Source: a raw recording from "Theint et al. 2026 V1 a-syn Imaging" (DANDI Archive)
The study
Lewy body dementias involve alpha-synuclein aggregates in cortical neurons and impaired visual perception. The authors inject primary visual cortex (V1) of Thy1-jRGECO1a mice with alpha-synuclein pre-formed fibrils, which seed aggregates, or a control solution, then image the awake mice through a cranial window over the following months.

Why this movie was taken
It is one of many recordings of spontaneous or visually evoked activity. Mouse 973, awake and head-fixed, 3 months after injection; the file does not say which injection. Two-photon imaging of upper-layer V1; depth not given. Left: jRGECO1a fluorescence, a red calcium indicator that brightens in neurons and their processes when they fire; it does not report aggregates. Right: same field, dF/F against each pixel's 30th percentile in this clip, black 0% to white +60%; faint flickering grain is photon noise. By protocol, gratings drifting in one of 8 directions were shown to the opposite eye for 1 s, with 3 s of gray between; onsets and directions are not recorded. Excerpt of 59.6 s, 150 frames, 0.4 s apart, each averaging four raw frames (10 Hz). Pixels 1.1 µm. Rigidly aligned and smoothed; depth motion and bleaching uncorrected; possibly rotated or mirrored.

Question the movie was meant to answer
Which neurons in this field change activity while gratings are shown, when, and how strongly?

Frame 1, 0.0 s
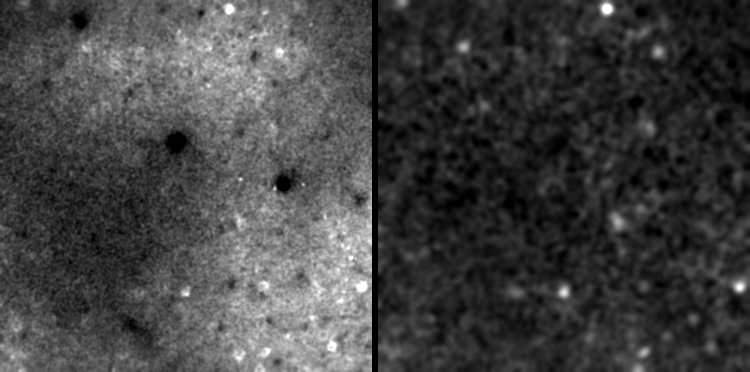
This is a patch of upper-layer mouse V1 about 0.4 mm wide, where excitatory neurons sit in a dense mesh of dendrites and axons (neuropil). Thy1 typically drives jRGECO1a in a subset of pyramidal cells. Spikes open voltage-gated calcium channels, calcium binds the indicator, and the cell brightens, then fades; in V1 of anaesthetised mice from these lines the half-decay is 0.11-0.18 s (PMC6181368), so each 0.4 s frame reports very recent firing rather than single spikes. Several labelled somata show as rings, because the indicator is largely kept out of the nucleus, while the diffuse glow is mostly neuropil. The large dark discs are probably penetrating vessels, whose blood carries no indicator, and the broad dim region may lie beneath a surface vessel or simply express less.

In mouse V1, many such neurons respond selectively to grating direction, so successive gratings should recruit different subsets over ongoing spontaneous and behaviour-linked activity. The wider study asks whether seeded alpha-synuclein alters this; this mouse's injection is unstated.

Somatic activity is sparse now: a few compact, soma-sized sources reach 50-60% above their own baselines, including two in the close-up and one at the field's top edge, with several weaker ones. The neuropil is raised too, by about 9% across the whole field. One frame cannot show whether these signals are rising or decaying, or whether a grating is present.

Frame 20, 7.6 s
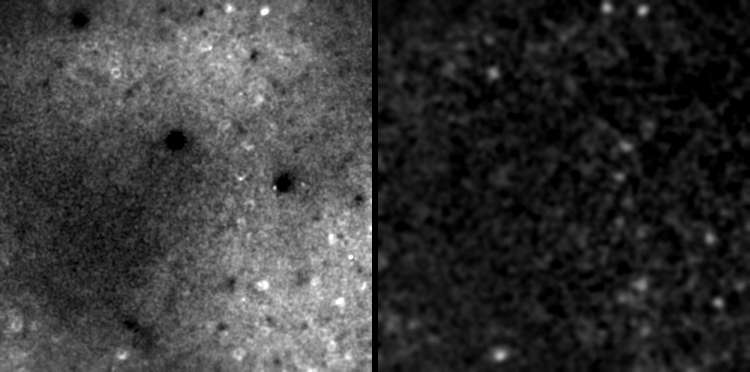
Firing passes between small, changing sets of neurons rather than sweeping through all somata. The two strongest cells in the right-hand part of the field at 0.0 s are almost back at baseline by 0.4-1.2 s, as expected once spiking stops and calcium is cleared. By 1.2 s two other cells have flared, and further ones follow at 5.2 s and 6.4 s. Some return: two lower-right neurons reach almost 40% together at 4.0 s and both rise again, to almost 30%, at 7.6 s, when the top-edge cell is up again, now with a neighbour. That interval is close to one 4 s stimulus cycle, so shared grating drive is possible, but two coincidences could also be chance, and without grating onsets neither visual drive nor spontaneous firing can yet be assigned.

The diffuse signal falls from about 9% to slightly below baseline within the first 0.4 s, then swings between 0 and 9% over the whole field. Such shared change fits common input to dendrites and axons, which carry calcium signals of their own.

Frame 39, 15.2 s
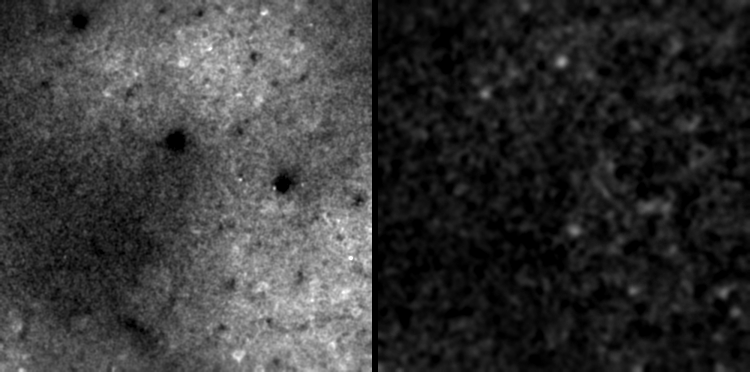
Neuropil across the whole patch rises and falls together while individual neurons keep taking brief turns. Diffuse fluorescence drops to 7-9% below baseline at 8.4-8.8 s, climbs to about 9% above it at 12.0 s, strongest toward the upper right, and falls to 13% below by 12.8 s. The two troughs lie 4 s apart, matching the stimulus cycle, so a volley of grating-driven input followed by a pause is plausible, though two cycles prove little. The vessels keep their size through both troughs, and tiny stationary bright specks keep their contrast, as they would not if the tissue had left the focal plane.

The top-edge pair and the strong bottom-edge neuron have lost their calcium signal by 8.8 s and stay quiet at 10.0 s when the background has recovered, so their firing really stopped. A small group above the central field then turns on at 10.0-10.8 s, and a ring-shaped soma near the right edge and a source beside a vessel at 11.2 s. With the 12.0 s neuropil rise, a lower-left corner neuron reaches 55% and an upper-right cell and one low in the field join it; all have faded by 12.8 s. Two upper neurons plus one near the centre follow at 15.2 s.

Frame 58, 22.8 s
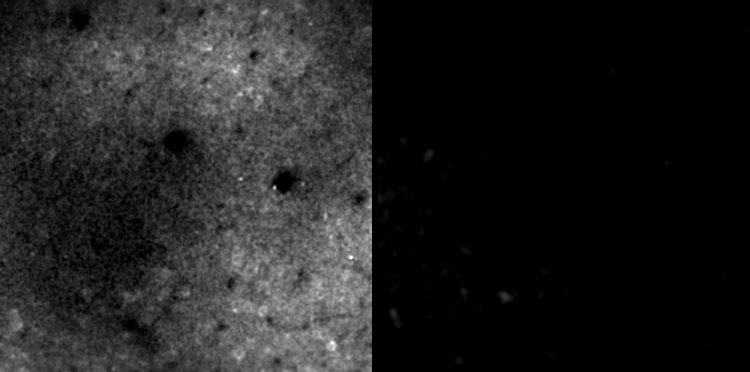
Shared neuropil activity keeps rising and falling on top of brief single-cell firing. Diffuse fluorescence rises at 16.4 s and again at 20.0 s, about 4 and 8 s after the 12.0 s rise, which makes pacing by the gratings more likely. Spontaneous changes are superimposed: the field is also raised at 18.0 s, and it falls 8-11% below baseline at 19.2, 22.0 and 22.8 s, off that rhythm. Vessels and stationary bright specks show no consistent loss of sharpness in these troughs, so reduced neuropil calcium explains them better than loss of focus.

The lower-left corner neuron active at 12.0 s reaches about 50% at 16.4 s, alongside a small lower-right group, and its signal is gone by 17.6 s; its two bouts are about one stimulus cycle apart, as a grating-driven cell would show. A lower-right neuron reaches the +60% ceiling at 18.0 s and has halved within 0.4 s, a burst outside that rhythm. At 20.0 s an upper-right neuron nears the ceiling with the top-edge cell also raised, and a neuron above the central field follows at 20.4 s; all are near baseline by 21.6 s while the background is up. The field is dark again at 22.8 s, so weak firing there could still be hidden.

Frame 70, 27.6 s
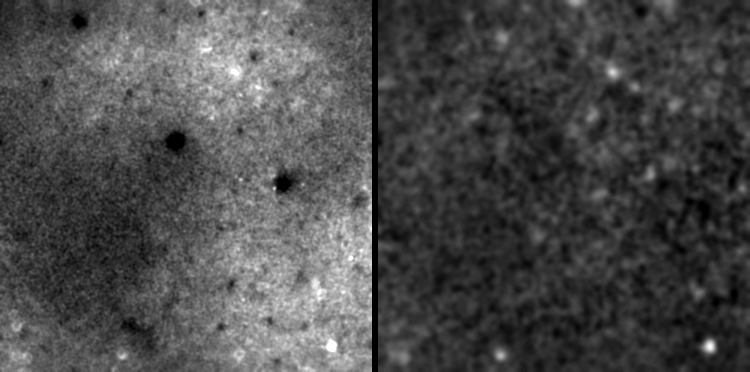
The gratings now probably show themselves as a shared neuropil response. Diffuse fluorescence rises about 8-10% at 23.6-24.0 s, falls to 7% below baseline at 24.4 s, recovers to smaller peaks in between, and rises 12% at 27.6 s. With the rises at 12.0, 16.4 and 20.0 s, this makes a run of increases about 4 s apart, the stimulus cycle. In other work, V1 neuropil responds to drifting gratings more reliably than nearby somata do (PMC5519560). The signal of the dim region rises in proportion with the rest, and stationary bright specks keep their contrast, so neither stray light from the screen nor a change of focus is needed to explain it.

At 23.6-24.4 s a few cells rise briefly, including the top-edge neuron at 24.0 s. At 27.6 s a lower-right neuron jumps from baseline to about 50%, far beyond its surroundings, so it probably fired with that volley. A bottom-edge soma and a neuron above the central field rise more modestly. An upper-right cell raised at 26.0-26.4 s fades by 26.8 s, between the volleys, so it looks spontaneous. Which direction was shown remains unknown.

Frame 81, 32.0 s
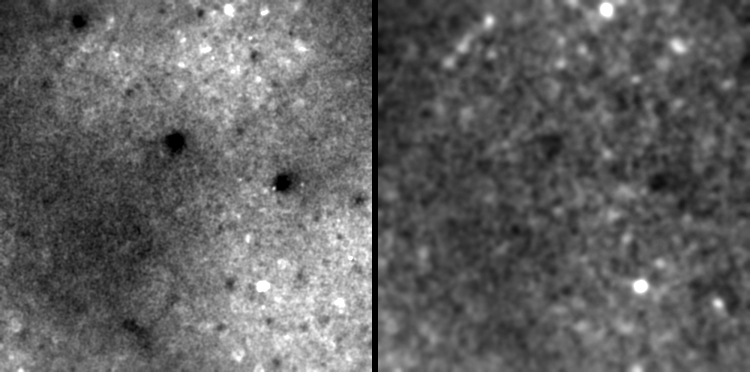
A strong volley of shared input now reaches the patch, while some neurons fire on their own schedule before it. Diffuse fluorescence stays near baseline at 28.8-29.6 s, then climbs to 17-21% at 31.6-32.0 s, about 4 s after the 27.6 s rise and so probably a grating response.

Before the volley, a neuron to the left of the central vessel peaks at 29.2 s and fades at 29.6 s, as calcium clearance after a short burst would look. A lower-right neuron flares at 29.6-30.0 s, weakens by 30.8 s, then climbs to the +60% ceiling at 32.0 s, so it probably fired in two bouts and only the second coincides with the volley. One top-edge neuron peaks at 29.6 s and is still strong at 30.4 s, and an upper-right-edge neuron is bright from 30.0 to 30.8 s.

With the volley, a different top-edge neuron reaches the ceiling; it was also the bright top-edge cell at 0.0 s. The interval, 32 s, equals eight cycles, the time eight directions shown in a fixed order would take to come round. At upper left a thin line at 31.6 s becomes a beaded row at 32.0 s, probably one neurite carrying calcium, although a row of cells is possible.

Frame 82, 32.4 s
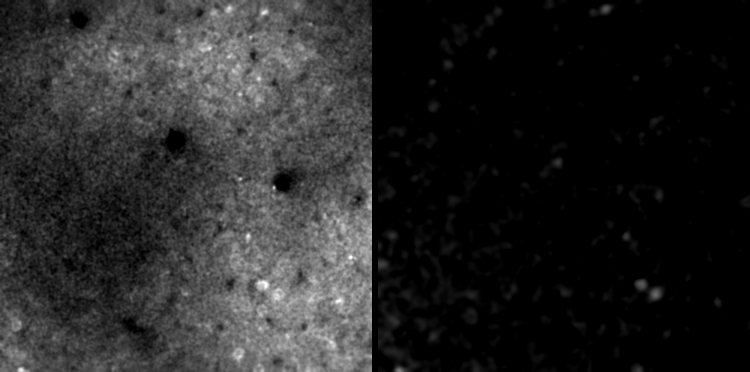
The volley of shared input has ended, and neuropil calcium has cleared within one frame. Diffuse fluorescence falls from 21% above to 4% below baseline. That speed is compatible with this indicator, whose half-decay in V1 of such mice is 0.11-0.18 s (PMC6181368), and a fall just after the expected grating period is what the cycle predicts. The central and right vessels keep their size and the stationary bright specks their contrast, so loss of focus is a weak explanation.

The strong lower-right neuron falls from the +60% ceiling to about 13%, so its firing has probably stopped with some calcium left. The top-edge neuron drops just as steeply, and the one farther right also fades; these steps need no defocus.

Directly beside the lower-right neuron, a second soma stands out because its surroundings have dimmed. It was already at about 35% at 32.0 s and still holds about 20%, so it outlasts the volley and probably keeps firing, rather than starting now.

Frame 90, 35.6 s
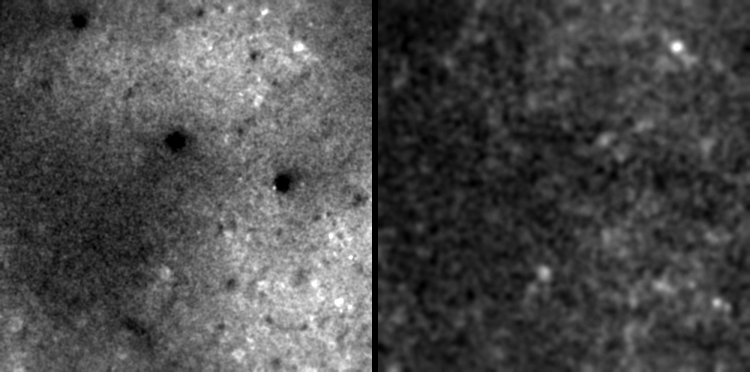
Neurons take brief turns between two shared volleys. Diffuse fluorescence is lowest, about 8% below baseline, at 32.8 s, recovers by 33.6 s, stays modestly raised and then jumps to 13% at 35.6 s, about one stimulus cycle after the 31.6-32.0 s volley and so probably another grating response.

In between, the soma beside the strong lower-right neuron is raised again at 33.2-33.6 s, which fits continued firing. A right-edge neuron is raised at 33.6-34.0 s and weaker at 34.4 s while the background changes little, so its calcium probably cleared. The lower-right neuron from 32.0 s is near baseline at 33.6 s but at 35% at 34.4 s, suggesting another bout outside the volley. Upper-left sources also appear at 34.4 s; one climbs to nearly 60% at 34.8 s and has halved by 35.2 s, one of the clearest bursts here and before the volley.

With the 35.6 s rise, an upper-right neuron goes from about 30% to the +60% ceiling, a soma beside the dim region reaches 40%, and one of the lower-right neurons seen at 4.0 s is up again. The active pattern resembles 4.0 s more than any other earlier moment, nearly 32 s before, as a repeated direction would produce.

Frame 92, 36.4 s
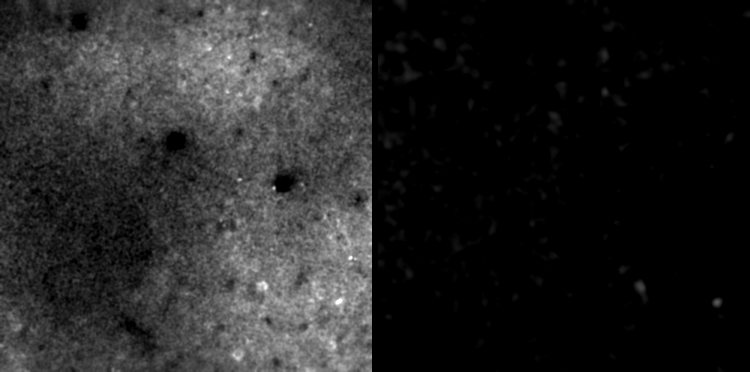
The shared volley that peaked at 35.6 s is over by 36.4 s, and neuropil calcium has fallen below baseline. The upper-right neuron falls from the ceiling to about 24% at 36.0 s and is gone at 36.4 s, a pace that calcium clearance alone allows with this fast indicator. A neuron above the central field and the top-edge neuron stand out at 36.0 s instead, while the soma beside the dim region fades.

Diffuse fluorescence is 5% below baseline at 36.4 s, least so at upper left. The same sequence, a rise of under a second and then a trough, was seen around the 31.6-32.0 s volley, so the troughs themselves may be the quiet that follows a grating response. Stationary bright specks keep their contrast, so the tissue need not have moved in depth.

Two lower-right somata remain faintly raised, at roughly 10%. Both were also raised at 35.6 s, so they probably hold residual calcium or are still firing.

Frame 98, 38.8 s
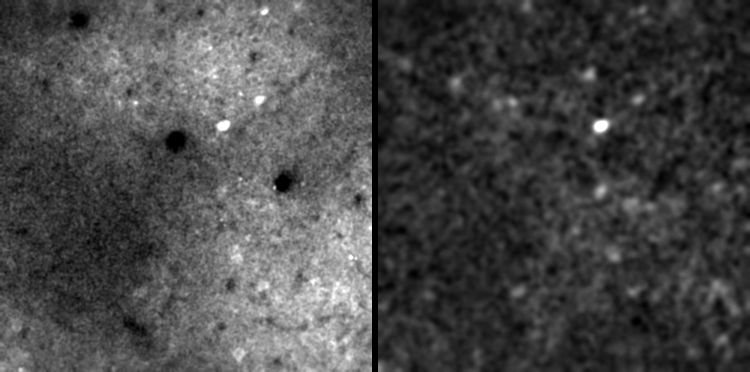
A neuron close to the right of the central vessel has just fired strongly. It is near baseline at 38.4 s but reaches or exceeds the +60% ceiling at 38.8 s, while its surroundings rise only slightly, so spike-driven calcium entry explains it. A neuron above the central field peaks earlier, at 38.4 s, then weakens even as the background brightens, as expected when firing stops and calcium clears. Both precede the next expected grating time, given volleys about every 4 s so far (27.6, 31.6-32.0, 35.6 s), so they are more likely spontaneous or behaviour-linked than direct grating responses.

Before this, neuropil reaches a minimum 10% below baseline at 37.2 s, extending the trough after the 35.6 s volley, then jumps to 9% above it at 38.0 s and 11% at 38.8 s. That recovery also precedes the next expected grating, so not all shared input is visual. Vessels and stationary bright specks keep their size and contrast through the trough.

At 38.0 s the upper-left source that burst at 34.8 s returns with neighbours in a row slanting down to the right. This is a different set from the beaded row at 32.0 s, and its spots change unevenly, which favours separate cells.

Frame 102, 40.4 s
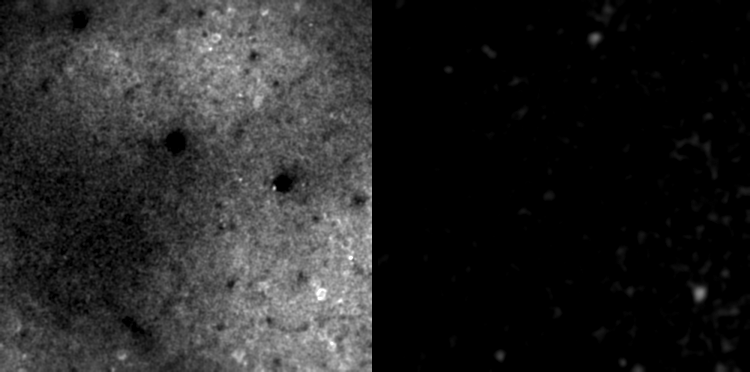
The neuron beside the central vessel has ended its burst, falling from the ceiling to about 35% at 39.2 s and 29% at 39.6 s, when the neuropil itself is up 14%, and to baseline by 40.4 s. Calcium clearance explains that loss.

A new shared volley arrives at 39.6 s, 4 s after the last. With it a lower-right soma and the top-edge neuron approach the +60% ceiling, and an upper-left pair and a bottom-edge cell exceed 40%. Both the top-edge and the bottom-edge cell were also raised at 7.6 s, and this frame resembles 7.6-8.0 s more than any other earlier one. Since 32 s is eight stimulus cycles, the same grating direction has probably come round again, and these two cells are good candidates for grating responses.

The volley then ends, with neuropil only 2% above baseline at 40.0 s and 5% below at 40.4 s. The bottom-edge cell holds about 43% through the first drop, suggesting retained calcium or continued spiking, then fades. The two clearest sources left are somata in the upper field and at lower right. They may be firing after the volley, because the stationary specks show no change of focus.

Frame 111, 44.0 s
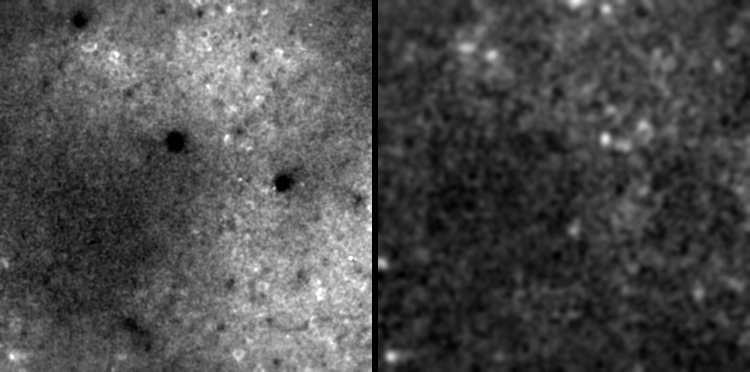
Two different ensembles fire either side of a quiet spell. At 41.6 s, between expected gratings, a left-edge source, two upper-left sources and one low in the centre stand out; all are near baseline by 42.0 s, so their calcium cleared quickly. Neuropil then stays 8-11% below baseline from 42.0 to 42.8 s. This is off the rhythm of the gratings and the stationary bright specks keep their contrast, so it is probably a spontaneous lull in shared input.

The next volley builds on schedule at 43.6 s and reaches 13% at 44.0 s, stronger in the upper field. A new set leads: a tight group between the two large vessels, two somata higher in the upper left, top-edge cells, a left-edge cell well below the one seen at 41.6 s, and a lower-left corner neuron at about 45%. The corner neuron, one of the upper-left somata and the bias toward the upper field were all present at 11.6-12.0 s, and 12.0 s is among the closest earlier matches to this pattern. A gap of 32 s, eight cycles, again points to the same grating direction returning, although the direction itself is unknown.

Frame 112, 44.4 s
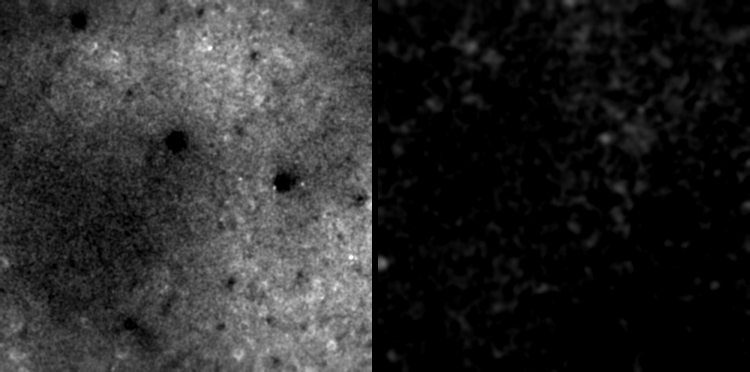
The volley has ended, and most cells that fired with it lose their calcium signal within one frame. Diffuse fluorescence falls from 13% above to slightly below baseline, and ends lower in the lower field than in the upper right. The upper field was also higher at 44.0 s, so this gradient is better read as uneven input across the patch than as a tilt of the tissue. The stationary bright specks keep their contrast.

Between the two large vessels, the strongest neuron of the group falls from 50% to about 20%, probably residual calcium, while its neighbours merge into a weak patch. The upper-left somata drop to about 10%, and the top-edge and lower-left corner cells nearly vanish. The left-edge cell that was at 40% keeps roughly 23%, so it may fire a little longer than the rest. These falls fit the fast decay of the indicator, so the group probably stopped firing nearly together as the stimulus ended.

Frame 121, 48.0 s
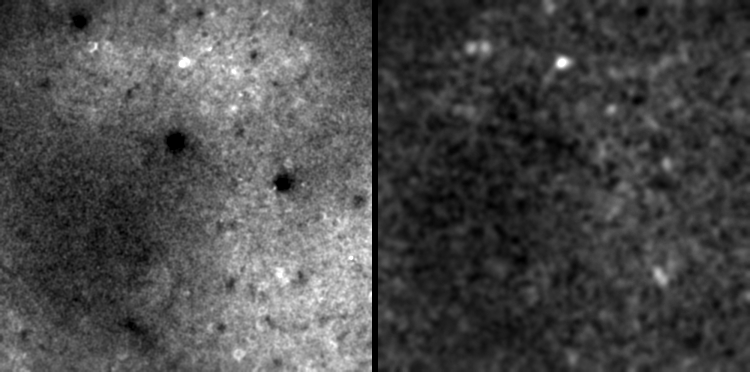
A neuron above the central field has begun the strongest burst of this interval. It is near baseline at 46.8 s, reaches the +60% ceiling by 47.2 s and is still there at 48.0 s, while its surroundings change far less. Sustained spiking is probably needed, because calcium from one brief burst would largely clear within a frame or two. It starts slightly before the shared rise expected with the next grating, so it may be spontaneous.

Before this, neuropil is slightly below baseline at 44.4-44.8 s, after the 44.0 s volley, when a lower-right soma rises for one frame and probably fires. As shared activity returns, an upper neuron leads at 45.6-46.0 s and others at 46.4 s; an upper-right cell holds part of its signal at 46.8 s and fades further by 47.2 s, as clearance would allow.

At 48.0 s neuropil rises 12%, 4 s after the previous volley, and an upper-left pair and a lower-right soma reach about 40%. These newcomers appear with the shared rise, so they are plausible grating-driven cells.

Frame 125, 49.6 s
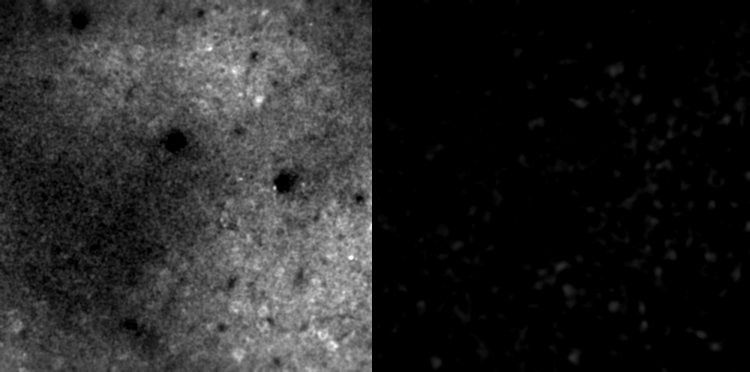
The neuron above the central field fires in at least two bouts. Its signal falls from the ceiling to about 22% at 48.4 s, rebounds to nearly 50% at 48.8 s although neuropil barely changes, and has cleared by 49.6 s. Renewed spiking explains the rebound best, because neither the field nor its stationary bright specks show a matching change of focus.

Other cells change around it as the 48.0 s volley ends. The lower-right soma from 48.0 s drops from 44% to 10% at 48.4 s, when another lower-right soma and a source just below the right vessel are modestly raised. At 48.8 s two right-edge neurons reach about 36%, with a weaker cell near that vessel, far more than the small background recovery, so some probably fired. The right-edge pair has halved by 49.2 s.

By 49.6 s neuropil is 4% below baseline nearly everywhere. This trough comes later than those after most volleys, so a spontaneous fall in shared input is more likely than a direct after-effect of the grating.

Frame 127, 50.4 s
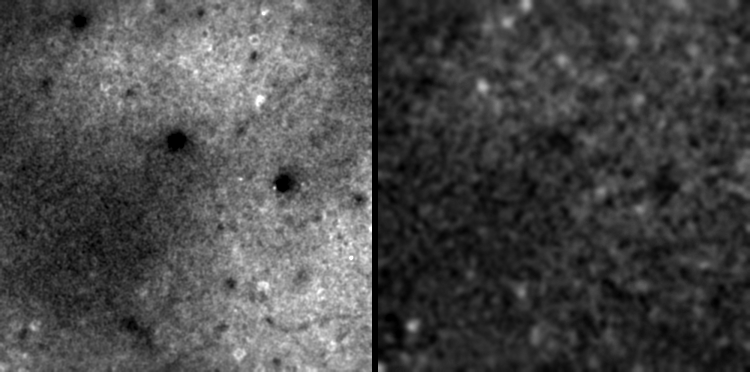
Shared activity returns across the patch, first in part of it. At 50.0 s only the upper-right neuropil rises, to about 3% above baseline, while the lower field stays low; by 50.4 s diffuse fluorescence is about 12% above baseline nearly everywhere. This comes about 2.4 s after the 48.0 s volley, between expected gratings, so it probably reflects spontaneous or behaviour-linked input rather than a grating. The uneven start fits neural input better than tissue movement, because the stationary bright specks keep their contrast.

Two upper-right sources reach about 23% at 50.0 s and lose their lead at 50.4 s, when the background rises around them. Modest rises then mark an upper-left neuron at about 40%, two top-edge cells, a lower-left neuron at 35% and weaker sources between and just below the large vessels. This is not the 44.0 s set: the lower-left neuron is a different cell, the corner neuron of 44.0 s stays quiet, and the overall pattern is unrelated. A spontaneous event could well recruit such a different group.

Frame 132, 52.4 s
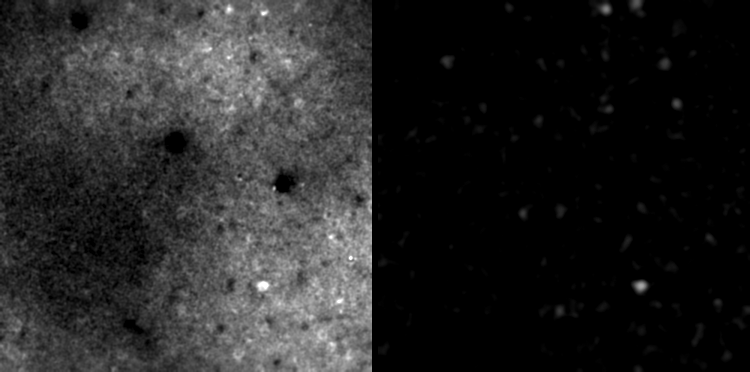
Several neurons fire with the next shared volley. Neuropil rises from 4% at 51.2 s to 10% at 52.0 s, 4 s after the 48.0 s rise, as the gratings would pace it. The filled soma at lower right, hardly above its background at 50.4 s, climbs through about 40% at 51.6 s to the +60% ceiling at 52.0 s. The top-edge neuron jumps to the ceiling within the last 0.4 s, and a lower-right soma nearer the edge, also active at 4.0 and 7.6 s, reaches about 50%. The top-edge cell was raised at 20.0 s, 32 s earlier, and at 32.0 and 39.6 s, always with a volley, so it is one of the best grating-driven candidates here, apparently for more than one direction.

Other cells lead earlier: several upper cells and a bottom-edge cell appear at 51.6 s and weaken by 52.0 s, a difference in timing within the volley. The 50.4 s set does not return as a group, which fits a separate event.

By 52.4 s neuropil is 5% below baseline. The lower-right neuron keeps about 33%, consistent with residual calcium, while the top-edge neuron has fallen to roughly 24% and the soma nearer the edge has nearly cleared.

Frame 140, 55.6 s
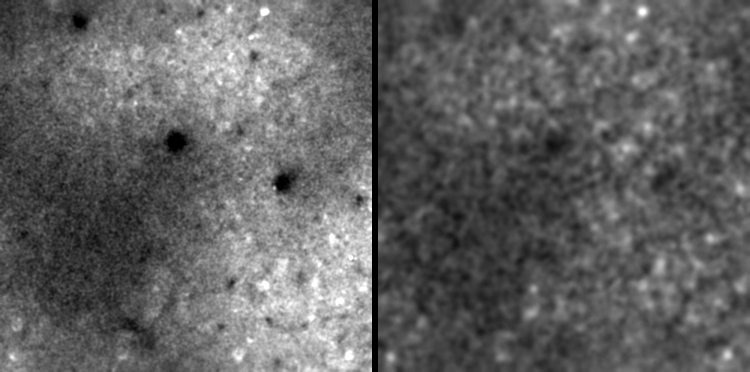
Neurons fire singly between two volleys, then the strongest shared rise since 32.0 s arrives. The lower-right neuron's signal is gone by 52.8 s, a fall that calcium clearance alone allows.

At 53.2 s neuropil recovers to 9% above baseline, and two neurons jump to nearly 60%: the cell right of the central vessel that burst at 38.8 s, and one lower in the field. They weaken at 53.6 s and have largely faded by 54.0-54.4 s. As at 38.8 s, the vessel neuron fires away from the expected grating time, so it looks spontaneously active. Other cells then lead briefly, including right- and bottom-edge somata.

A top-edge neuron, not the one active at 52.0 s, climbs from about 28% at 54.0 s to 56% at 54.8 s and stays above 50% to 55.6 s while neuropil first dims, so continued spiking is likely. Another lower-right neuron peaks at about 43% at 55.2 s.

At 55.6 s neuropil jumps by 20 points to 21% almost everywhere. It arrives 4 s after the last volley began, and its pattern matches 23.6-24.0 s best, 32 s before. A strong grating response therefore explains it better than refocusing, although arousal may add to its size.

